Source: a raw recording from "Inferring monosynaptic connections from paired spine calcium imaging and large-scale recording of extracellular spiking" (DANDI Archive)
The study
The authors grow embryonic Wistar rat cortical neurons on high-density microelectrode arrays, image calcium in dendrites and their spines while about 1,000 electrodes record network spiking, and ask whether the neuron driving a given spine can be identified by matching its calcium signal to the spike trains.

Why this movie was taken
It is one recording of many in that collection (culture 2610), not chosen for what it shows, so it may be uneventful. Activity is spontaneous; no stimulus or drug is recorded. One grey panel shows the whole field, a single spinning-disk confocal plane. The calcium indicator is not named; cell bodies, dendrites and spines brighten when their calcium rises. The faint regular grid is the chip's electrodes. Electrodes simultaneously recorded 87 sorted units, not necessarily the cells in view. Imaging ran at 9.8 frames/s; three raw frames are averaged per movie frame (about 0.31 s each), so fast changes are blurred. The 180 frames cover 0 to 54.92 s of an excerpt (raw frames 1154-1693 of 1800). Pixels are binned 2x2, contrast is fixed (gamma 0.6), and motion and bleaching are uncorrected. Scale is not recorded; the picture may be rotated or mirrored.

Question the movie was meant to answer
Does calcium fluorescence change in the neurons in view during spontaneous activity, and if so where and when?

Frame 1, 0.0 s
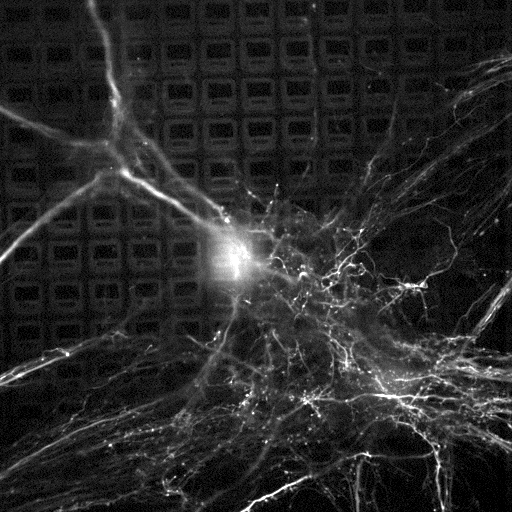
A cultured cortical network is spread across the electrode chip, and one large neuron dominates this plane. Its cell body is bright and blurred, probably because it bulges out of the thin focal plane, and it gives rise to several thick processes, probably dendrites. Two run off together over bare electrodes, near a point where other processes branch or cross. On its other side lies a dense mesh of fine, beaded neurites that merge into long bundles, probably mixed axons and thin dendrites from many cells. In such cultures, glutamate released onto a spine opens NMDA receptors and lets calcium into that spine, while an action potential opens voltage-gated channels and raises calcium through the soma and dendrites. Pumps and buffers then clear it over hundreds of milliseconds to seconds. The recording asks whether these two kinds of signal, local input and whole-cell firing, appear spontaneously here, so that spine events could be matched to spikes from a presynaptic unit.

One frame cannot give the state of activity. The soma and some neurites are bright, but brightness also depends on indicator content, thickness and focus, so this is only a baseline. The smooth, continuous main processes and the extensive arbor suggest a largely intact network.

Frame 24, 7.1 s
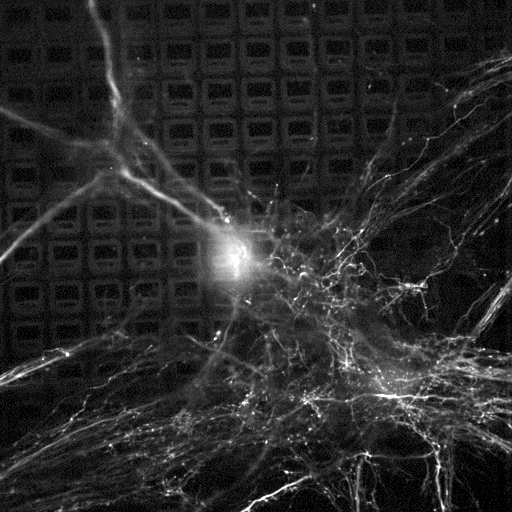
The large neuron fired strongly at 0.6–0.9 s, and four events followed near 2.5, 3.1, 5.5 and 7.1 s. In the first, calcium rose in its soma, its main dendrites, more than doubling in the one running outward, and the branched cluster beside the soma. The long fibre and the outlying bundles dimmed meanwhile, and the electrodes recorded only a moderate peak (173 spikes per 0.25 s). This is therefore mostly one cell's action potentials opening voltage-gated channels through its arbor, not the whole network.

The event at 3.1 s is the reverse: beads throughout the mesh, the long fibre and the bundles light up as the electrodes record 418 spikes per 0.25 s, while the large neuron adds little to calcium it already holds. Such shared axonal entry is probably recruited by recurrent excitation. The large neuron joins again at 5.5 s, but only weakly at 7.1 s, another network burst.

After 3.1 s the mesh loses half its signal in about 0.4 s, the main dendrites in about 1 s and the soma more slowly still, as expected for thick compartments loaded by heavy firing. At 7.1 s the main dendrites are dimmer than at 0.0 s, so that first frame was not a resting baseline. One bead at the edge of the field brightened alone near 4.3–4.6 s, between bursts; whether it is a spine or a bouton is unresolved.

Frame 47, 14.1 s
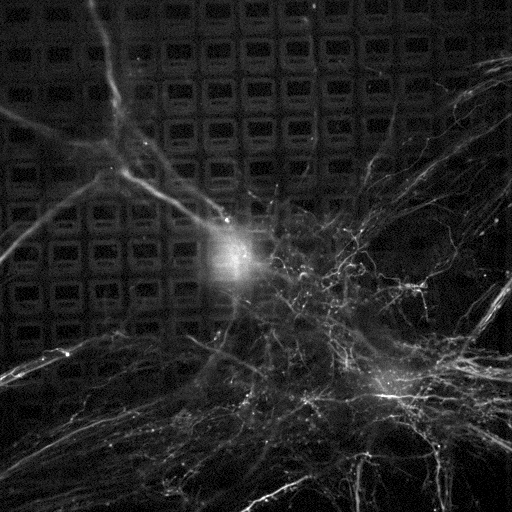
The network fired two strong bursts of similar size, near 10.4 and 12.6 s, after almost three quiet seconds. In each, calcium rose over two movie frames in beaded neurites throughout the mesh, the long fibre and the outlying bundles, as the electrodes recorded 359 and 424 spikes per 0.25 s. Most of the first had cleared by 11.7 s. The second had lost about half its signal by 12.9 s and was low again at 14.1 s. The shared timing suggests action potentials spreading through many axons by recurrent excitation.

The large neuron joined both bursts. Its soma and all of its main dendrites brightened together, the dendrites by roughly half of their quiet level, which is expected when its own spikes open voltage-gated channels along the arbor. Its rise is smaller in proportion than that of the fine neurites, as fits thick dendrites with less membrane per volume. The outlying bundle near the electrode edge on the soma's other side responded more strongly in the first burst than in the second, so the mix of active cells differs between bursts. Isolated spine signals cannot be distinguished from these shared rises.

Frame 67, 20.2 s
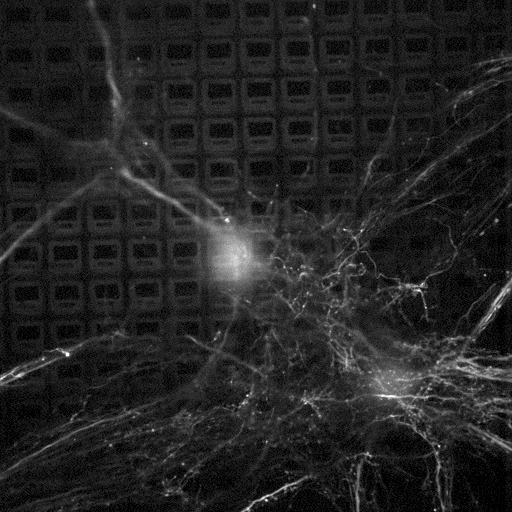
The network fired a series of three strong bursts, near 15.0, 15.6 and 16.9 s, and then fell quiet for more than three seconds. The electrodes recorded 453, 551 and 499 spikes per 0.25 s, so the later bursts were not weaker. A series of closely spaced bursts followed by a longer silence fits accumulating fatigue; in bicuculline-treated cortical cultures such series were modelled with synaptic depression plus a slower adaptation [PMC3795681].

The two large cells in this field diverge. A diffuse patch beside the long fibre, smooth processes leading from it, the oblique process below the large soma and the thick outlying bundles reach their highest calcium at 15.6 s and rise again at 16.9 s. They probably include a second, out-of-focus neuron and its dendrites, firing in every burst of the series. The large neuron joins moderately at 15.0 s, then its dendrites mostly keep dimming, with only small steps at 15.6 and 16.9 s. It therefore took little part in the strongest network firing.

After 16.9 s the mesh loses half its signal in about 0.5 s and the patch in about 0.8 s, so the second neuron's calcium probably clears more slowly after repeated firing. By 20.2 s all are low. No spine-restricted signal can be separated from these events.

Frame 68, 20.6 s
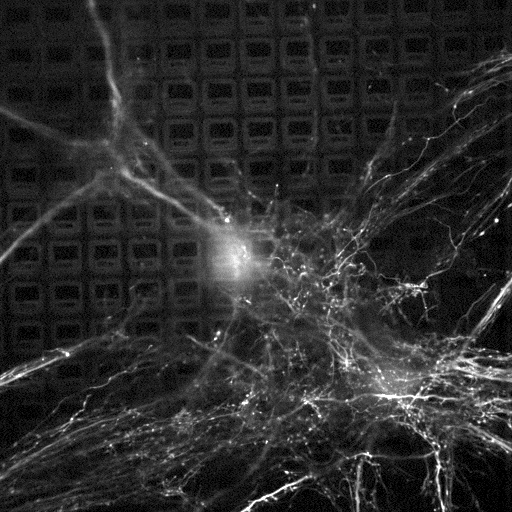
The network has gone from quiet to a strong burst within about one movie frame, roughly 0.3 s, as the electrodes record 494 spikes per 0.25 s. Calcium rises together in neurites across the mesh, the long fibre and the outlying bundles, with no resolvable direction of spread. This is faster than most earlier signals cleared, as expected when brief spike trains open voltage-gated channels and pumps then work more slowly.

The rise is conspicuously punctate. Many beads stand out along fibres that were dim at 20.2 s, including a thin, winding fibre crossing the electrodes beyond the mesh. Many are probably axonal varicosities, where calcium channels trigger transmitter release and the small volume magnifies the rise, but some could be spines.

Both large cells take part. The large neuron's main dendrites brighten by more than a third and its soma by about a fifth, together and along the whole arbor over bare electrodes, so it very probably fired. The diffuse patch, probably the second neuron, rises by about 40%. Because the beads rise with the whole network, none can be matched to a single presynaptic unit from these frames alone.

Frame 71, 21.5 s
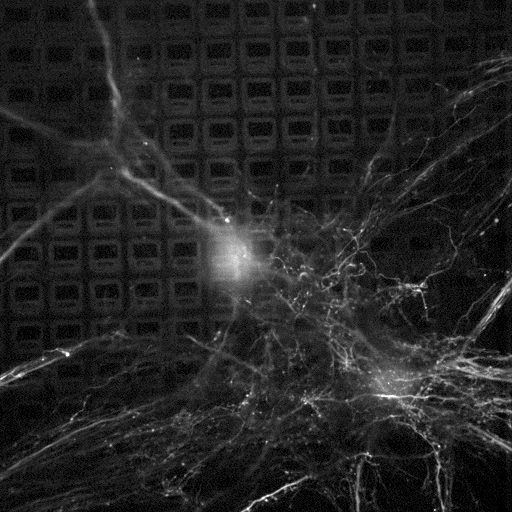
The burst has ended and calcium is being cleared across the network at a similar rate in small and large compartments. Beads in the mesh, the large neuron's main dendrites and soma, and the second neuron's diffuse patch all lose about half of their rise in 0.3 s and keep only about a seventh or less of it by 21.5 s. The winding fibre crossing the electrodes is faint again. Firing therefore probably stopped or dropped sharply within a few tenths of a second, leaving pumps, exchangers and buffers to outpace entry.

This is much quicker than the large neuron's clearance after the first seconds of the movie, when its dendrites took about a second to lose half their signal. The difference probably reflects load: one brief burst brings in little calcium, whereas heavy, repeated firing in thick dendrites strains buffers and extrusion for longer.

The patch still looks bright at 21.5 s, but its transient has nearly gone, so that remaining light is mostly resting or out-of-focus fluorescence. No bead rises independently of the shared decay.

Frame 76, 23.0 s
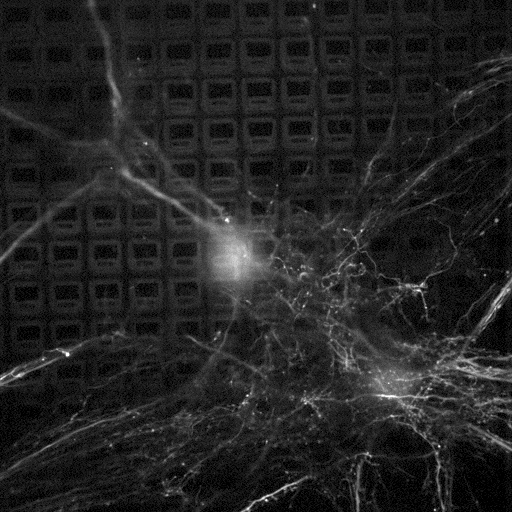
The network stays quiet through this interval, and the last of the burst's calcium is being cleared. The decline is now slow: most of the bead signal had gone by 21.5 s, and only a slight further dimming follows in the fine fibres, including the winding one beyond the mesh. A fast fall followed by a slow tail is what buffers and pumps would produce, with indicator unbinding probably contributing, although three-frame averaging and uncorrected bleaching prevent a firm separation.

No shared rise is visible by 23.0 s, about 2.4 s after the burst. Unlike the burst at 15.0 s, this one opened no rapid series, so a strong burst does not always bring another within a second or two. The probable second neuron's diffuse patch dims a little, and the large neuron's soma and main dendrites return to their level before the burst. No spine signal stands out, even with the network quiet.

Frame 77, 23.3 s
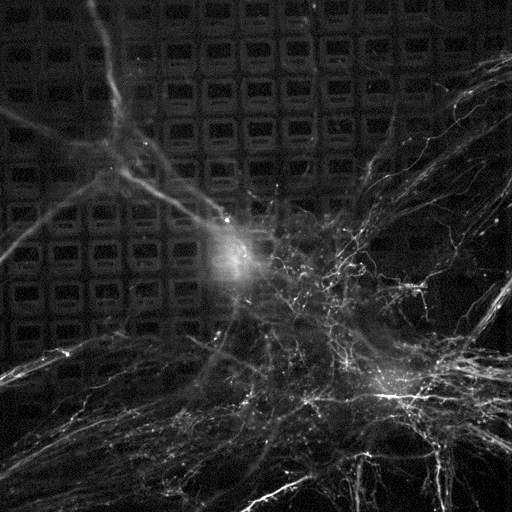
The network has fired another synchronous burst, again going from quiet to active within about 0.3 s. Calcium rises together in beads and fibres across the mesh, the long fibre and the outlying bundles, while the electrode grid stays unchanged. The winding fibre beyond the mesh, which also lit up at 20.6 s, lights up again, so at least some of the same axons probably join successive bursts. Some smooth, thicker processes in the lower mesh brighten too, which suggests that dendrites are active along with axons.

This burst comes about 2.7 s after the last. Recent intervals have ranged from about 0.7 s within the series at 15–17 s to about 3.6 s after it, so the spacing is irregular. Recovery of transmitter release or of excitability, together with chance triggering, probably sets it.

The electrodes record as many spikes as at 20.6 s (507 against 494 per 0.25 s), yet the mesh rises less than half as much. The recorded units are therefore not simply the cells in view, and different cells may carry each burst. The large neuron's main dendrites rise by only about a tenth, so its firing is uncertain, and the probable second soma brightens by about 15%. No bead can be singled out as local spine input.

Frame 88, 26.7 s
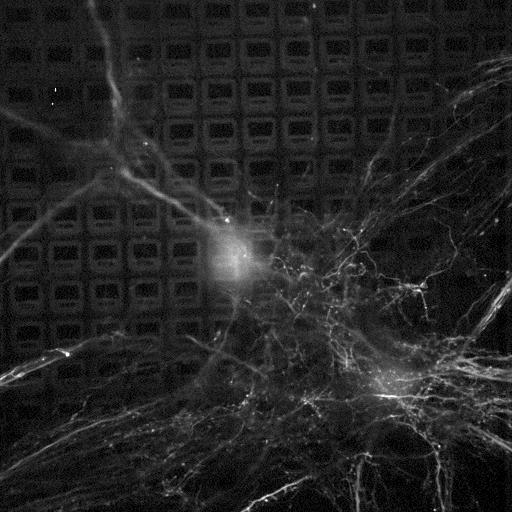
The network has ended its burst and is clearing calcium, with no new shared rise in the 3.4 s since 23.3 s. The steepest fall comes first: beads in the mesh and bundles are dimmer by 23.9 s and fade more slowly after about 24.5 s. By 26.7 s the winding fibre beyond the mesh is faint again. This repeats the earlier fast fall and slow tail, as expected if firing stopped and pumps and buffers took over.

The smooth processes in the lower mesh, probably dendrites, also return to low levels, confirming that their brightness at 23.3 s was mostly a transient. The branched cluster, bundle cores and diffuse patch stay bright, so much of their light probably reflects resting indicator.

This quiet period is at the long end of the earlier spacing, perhaps because recovery or spontaneous triggering is variable. The large neuron barely changes. Two sharp points over bare electrodes at 26.7 s are probably detector hits, not spine signals.

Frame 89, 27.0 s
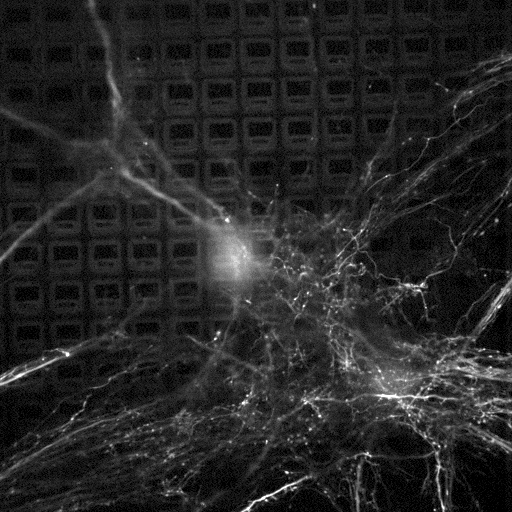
The network has fired another synchronous burst, again rising from quiet within about one movie frame and about 3.7 s after the last, as long a pause as the one before 20.6 s. Calcium rises together in beads throughout the mesh, in the outlying bundles and in the winding fibre beyond the mesh, which has now joined three successive bursts. Another thin beaded fibre, on the opposite side of the culture, brightens too. This repeated recruitment of thin fibres fits spikes spreading through a largely shared set of axons, probably by recurrent excitation.

The long fibre brightens along its length rather than only at beads, as do smooth processes in the lower mesh. Some of these are probably dendrites depolarized by synaptic input or back-propagating spikes. One outlying bundle, on the soma's far side from the long fibre, rises by about half, more than it did at 23.3 s, so the balance of active fibres changes between bursts. The large neuron's main dendrites rise by only about a tenth and its soma by less, so its firing remains unresolved. Some beads may be spines, but their shared onset hides any single input. The two sharp points at 26.7 s are gone, supporting detector hits.

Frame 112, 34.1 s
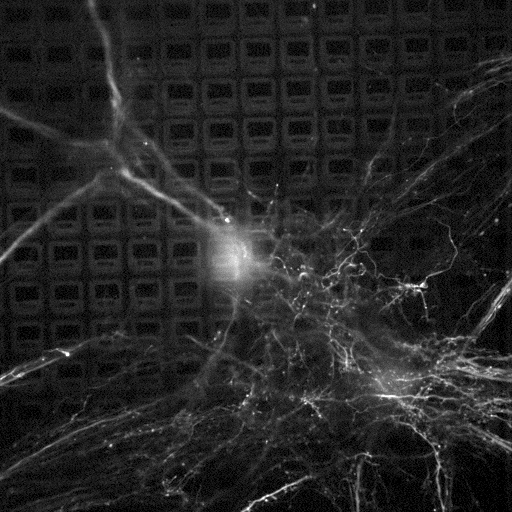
The network and the large neuron stayed active after the burst at 27.0 s, with three further events near 29.5, 32.2 and 33.4 s. At 29.5–29.8 s calcium rises in the mesh and also in the large neuron: its main dendrites by about a third, the branched cluster and curved process at the dark gap by about half. At 32.2 s a shared rise in beads, bundles and the long fibre is mostly gone within 0.3 s, and the large neuron joins weakly.

At 33.4 s the large neuron fires strongly while most fine fibres barely respond. Its soma, main dendrites, the process toward the lower mesh, the branched cluster and the curved process all rise within one frame, the last two roughly doubling, and the electrodes record only 126 spikes per 0.25 s. Their common timing suggests that these structures are one cell's arbor, filled by back-propagating spikes. By 34.1 s its soma has lost almost half of the rise, its dendrites about half and its fine branches more, which is why they stand out over a dim mesh. A focus shift is unlikely, because the electrodes and non-participating fibres keep their contrast.

At 30.7 s one bead in the mesh brightens several-fold against its surroundings while its neighbours do not, and fades within about a second. It could be a spine receiving local input or a single bouton. It does not light with the large neuron's firing at 33.4 s, so it is probably not that cell's spine.

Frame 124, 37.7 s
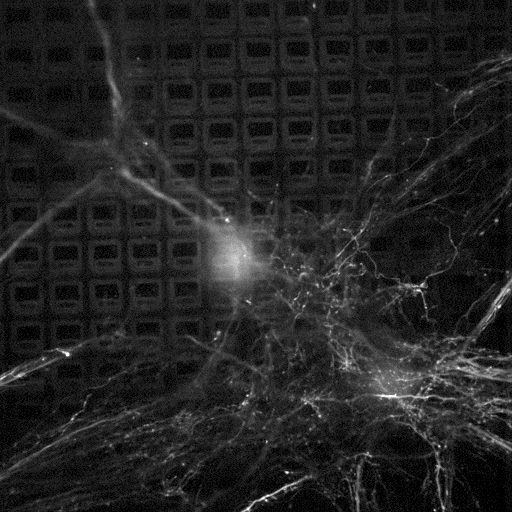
The network fired a burst at 35.0 s, cleared it within about a second, and produced a small event at 37.4 s that was already fading at 37.7 s. At 35.0 s beads and fine branches in the mesh, the bundles and the long fibre brighten together as the electrodes record 405 spikes per 0.25 s. They fade by 35.9 s, as expected for brief spiking followed by calcium removal. At 37.4 s the winding fibre beyond the mesh, the thin beaded fibre on the opposite side and the long fibre rise modestly, with 274 spikes per 0.25 s on the electrodes, while most mesh branches respond little. This is a partial burst carried mainly by thin fibres.

Between these two, at 35.9–36.5 s, a short row of beads on one thin fibre in the lower mesh lights up while its neighbours stay dim. Activity confined to a single fibre like this probably means that one axon fired on its own.

The large neuron follows a different course. Its main dendrites and the process toward the lower mesh decay from its firing at 33.4 s, with only a small step at 35.0 s and none at 37.4 s, so it was not clearly recruited by either network event.

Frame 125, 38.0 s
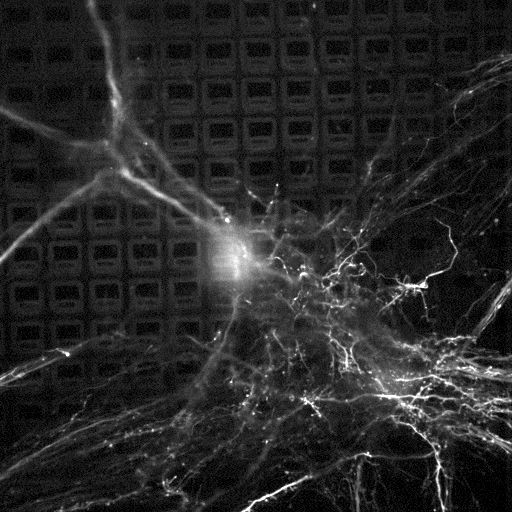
The large neuron has fired strongly, and its whole arbor fills with calcium within about 0.3 s. Its soma, main dendrites and the process toward the lower mesh rise together, and so do the curved process and branched cluster at the dark gap, which more than double. They probably belong to this cell, since they also rose with it at 33.4 s. Back-propagating spikes opening voltage-gated channels, with NMDA-receptor entry where synapses are active, would fill dendrites in this way. The long fibre rises too, by almost half, so probably at least one other cell joins.

This is not a network-wide burst. The electrodes recorded no listed population peak at this moment, and the outlying bundles and many thin beaded fibres do not rise. The winding fibre and the thin beaded fibre on the opposite side simply continue to fade from the small event at 37.4 s. Some axons were therefore active about 0.6 s before the large neuron; they may have helped to drive it, but the timing alone does not show that. The electrode grid and silent fibres keep their contrast, so a focus change does not explain the rise. Side protrusions on some processes are probably spines, but they brighten with their parent dendrites, so no local input can be separated.

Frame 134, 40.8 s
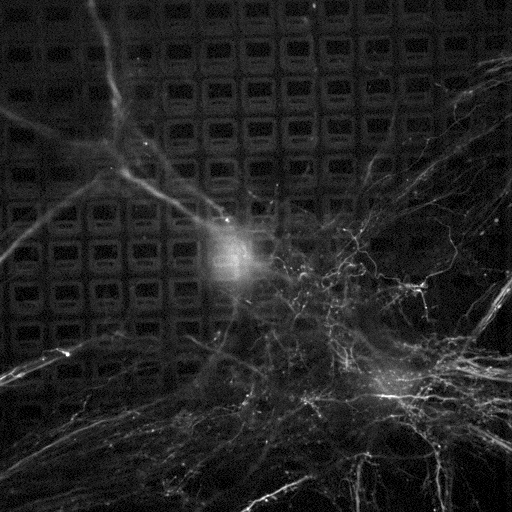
The large neuron has stopped firing and is clearing its calcium, and a separate, partial network event passes through on the way. Its curved process and branched cluster at the dark gap lose about half their signal in 0.3–0.4 s, its main dendrites in about 0.45 s and its soma in just over half a second. Clearance is thus quick after this single event, and only modestly slower where the cell is thickest. In neocortical cells, spine transients decay about twice as fast as those of dendrites [PMC2034355], so some dependence on size is expected.

At 39.3–39.6 s calcium rises again in the long fibre and in scattered beads and thin fibres, as the electrodes record 282 spikes per 0.25 s, then fades to a low level by 40.5–40.8 s. The long fibre responds along its length and holds its peak for two frames, more strongly than most neighbours, so its cell probably fired more or longer.

The large neuron shows only a slight step at 39.3 s. It may be refractory or weakly driven after firing 1.3 s earlier, although spill from the overlapping mesh could cause the step. No isolated spine event can be identified.

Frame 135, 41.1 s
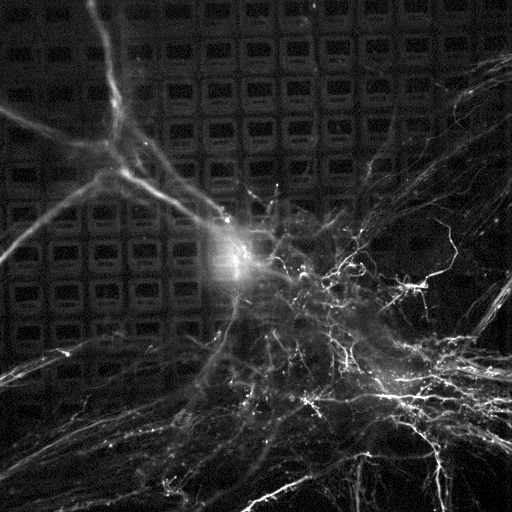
The large neuron has fired again, about 3.1 s after its event at 38.0 s, and once more mostly without the network. Calcium rises within 0.3 s in its soma, main dendrites, the process toward the lower mesh and the curved process and branched cluster at the dark gap, which roughly double. The electrodes record only 81 spikes per 0.25 s, the smallest population peak so far, and the outlying bundle on the soma's far side does not rise at all. Its own spikes, back-propagating through the arbor, are the likeliest source of this calcium. The long fibre joins, as at 38.0 s, so a few cells may share the drive.

The winding fibre beyond the mesh and the oblique process below the soma stay at their quiet contrast while the large neuron's branches brighten around them. They look fainter only beside those branches. Because they and the electrode grid are unchanged, a focal shift is not needed to explain the rise, and these silent structures probably belong to other cells.

Side protrusions along the bright branches, probably spines, light up with their parents. A local synaptic input would be hidden under this whole-cell signal.

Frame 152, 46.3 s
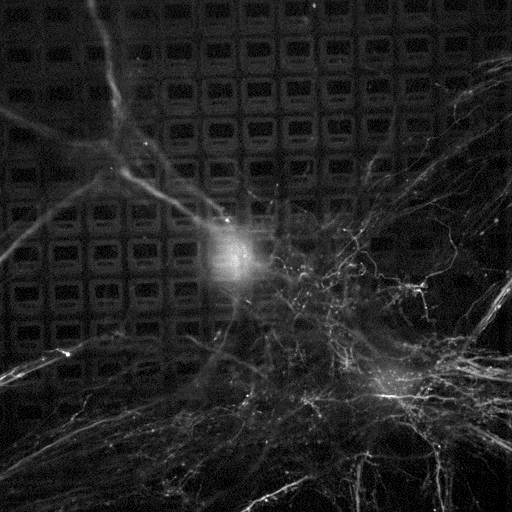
The large neuron fired on for at least another 0.3 s, and the network then burst twice, near 42.3 and 45.1 s. Calcium in its soma and main dendrites is higher at 41.4 s than at 41.1 s, while the fine fibres stay quiet, so its spiking continued. By 42.0 s it had lost part of this signal.

At 42.3 s a broad burst follows: beads across the mesh, the winding fibre, the long fibre and, most strikingly, the outlying bundle that was silent at 41.1 s all light up, as the electrodes record 269 spikes per 0.25 s. The large neuron joins, adding to calcium it still holds. The signal at 43.0 s is this burst decaying. At 45.1 s a smaller axonal burst (366 spikes per 0.25 s) lights the beads, thin fibres and the same bundle, while the large neuron shows only a small step; most of it is gone by 46.3 s.

After 42.6 s the mesh loses half its rise in about 0.3 s, the large neuron's dendrites in about 0.7 s and its soma in about 1.6 s. Three closely spaced rounds of firing probably loaded the thick compartments, which clear slowly. The oblique process below the soma keeps nearly constant contrast, so this decay is not optical. No isolated spine event can be identified.

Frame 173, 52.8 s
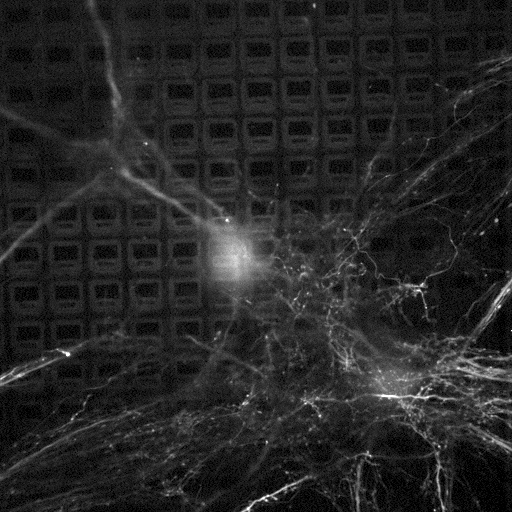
The network fired three events, near 47.2, 49.1 and 51.5 s, each carried by a different mix of cells, and another is just beginning at 52.8 s. At 47.2 s calcium rises in mesh beads, thin fibres, the long fibre and the large neuron's branches. By 47.6 s the thin fibres are already dimming, but the large neuron's soma, main dendrites, cluster and curved process are still climbing, its dendrites to about half above their quiet level. It very probably fired, and kept firing after the axons had peaked.

At 49.1 s the burst is axonal: the winding fibre and other beads rise by a quarter or more (353 spikes per 0.25 s on the electrodes), while the large neuron barely responds. At 51.2–51.5 s the long fibre leads. It rises by more than half, as does a spiny dendrite in the lower culture that tracks it and probably belongs to the same cell, while the large neuron's cluster and curved process hardly change and the electrodes record only 192 spikes. Different subsets of a shared circuit thus carry successive events.

At 52.8 s the long fibre, the bundles and the winding fibre have risen again above 52.5 s, so this is renewed entry at the onset of a burst, not leftover calcium. No isolated spine event is identifiable.

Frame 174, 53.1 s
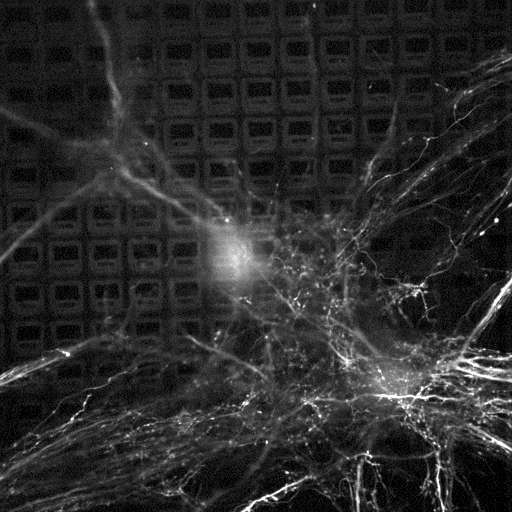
The network fires another strong, synchronous burst, building on the small rise at 52.8 s to widespread calcium entry within about 0.3 s, as the electrodes record 484 spikes per 0.25 s. It comes only about 1.6 s after the event near 51.5 s. Recovery between bursts can therefore be brief, perhaps because that event recruited only part of the circuit. Calcium rises together along the long fibre and its neighbours, in the outlying bundles, and in rows of beads along the branch descending from the long fibre. The winding fibre beyond the mesh and the thin beaded fibre on the opposite side join again, so a largely shared set of axons probably fires.

The diffuse patch brightens by almost half, and with it the oblique process below the soma, whose contrast doubles, and smooth processes between the patch and the mesh. This is the group that rose together at 15.0–16.9 s, so the second neuron probably fires here with its dendrites.

The large neuron does not clearly join. Its soma and main dendrites rise by only about a tenth, and its curved process at the dark gap hardly changes, the opposite of 41.1 s. The two neurons can thus be recruited separately. The beads, some possibly spines, rise with the network, hiding any single input.

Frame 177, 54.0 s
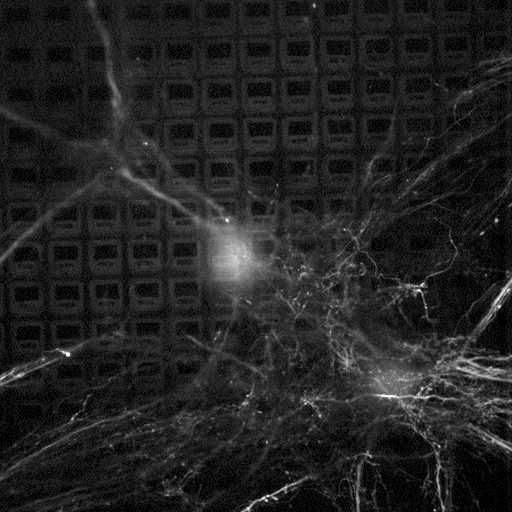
The network's burst has ended, and calcium is leaving its neurites at slightly different rates. The steepest fall comes in the first 0.3 s: beads along the branch descending from the long fibre, in the mesh and in the outlying bundles lose most of their rise by 53.4 s, then fade more gradually to 54.0 s. The winding fibre and the thin beaded fibre on the opposite side become faint again. The burst's firing therefore probably stopped soon after 53.1 s, letting buffers and pumps overtake entry.

The diffuse patch and the oblique process below the soma fall with the rest, as expected if the second neuron stopped firing too. The long fibre keeps about a third of its rise at 53.4 s, somewhat more than the mesh, and its thick segment stays brightest, perhaps from resting indicator and slower clearance.

The curved process at the dark gap stays at its quiet level while its neighbours fade around it, and the large neuron shows no transient to clear. This confirms that it took little part in the burst. No isolated spine event can be identified.

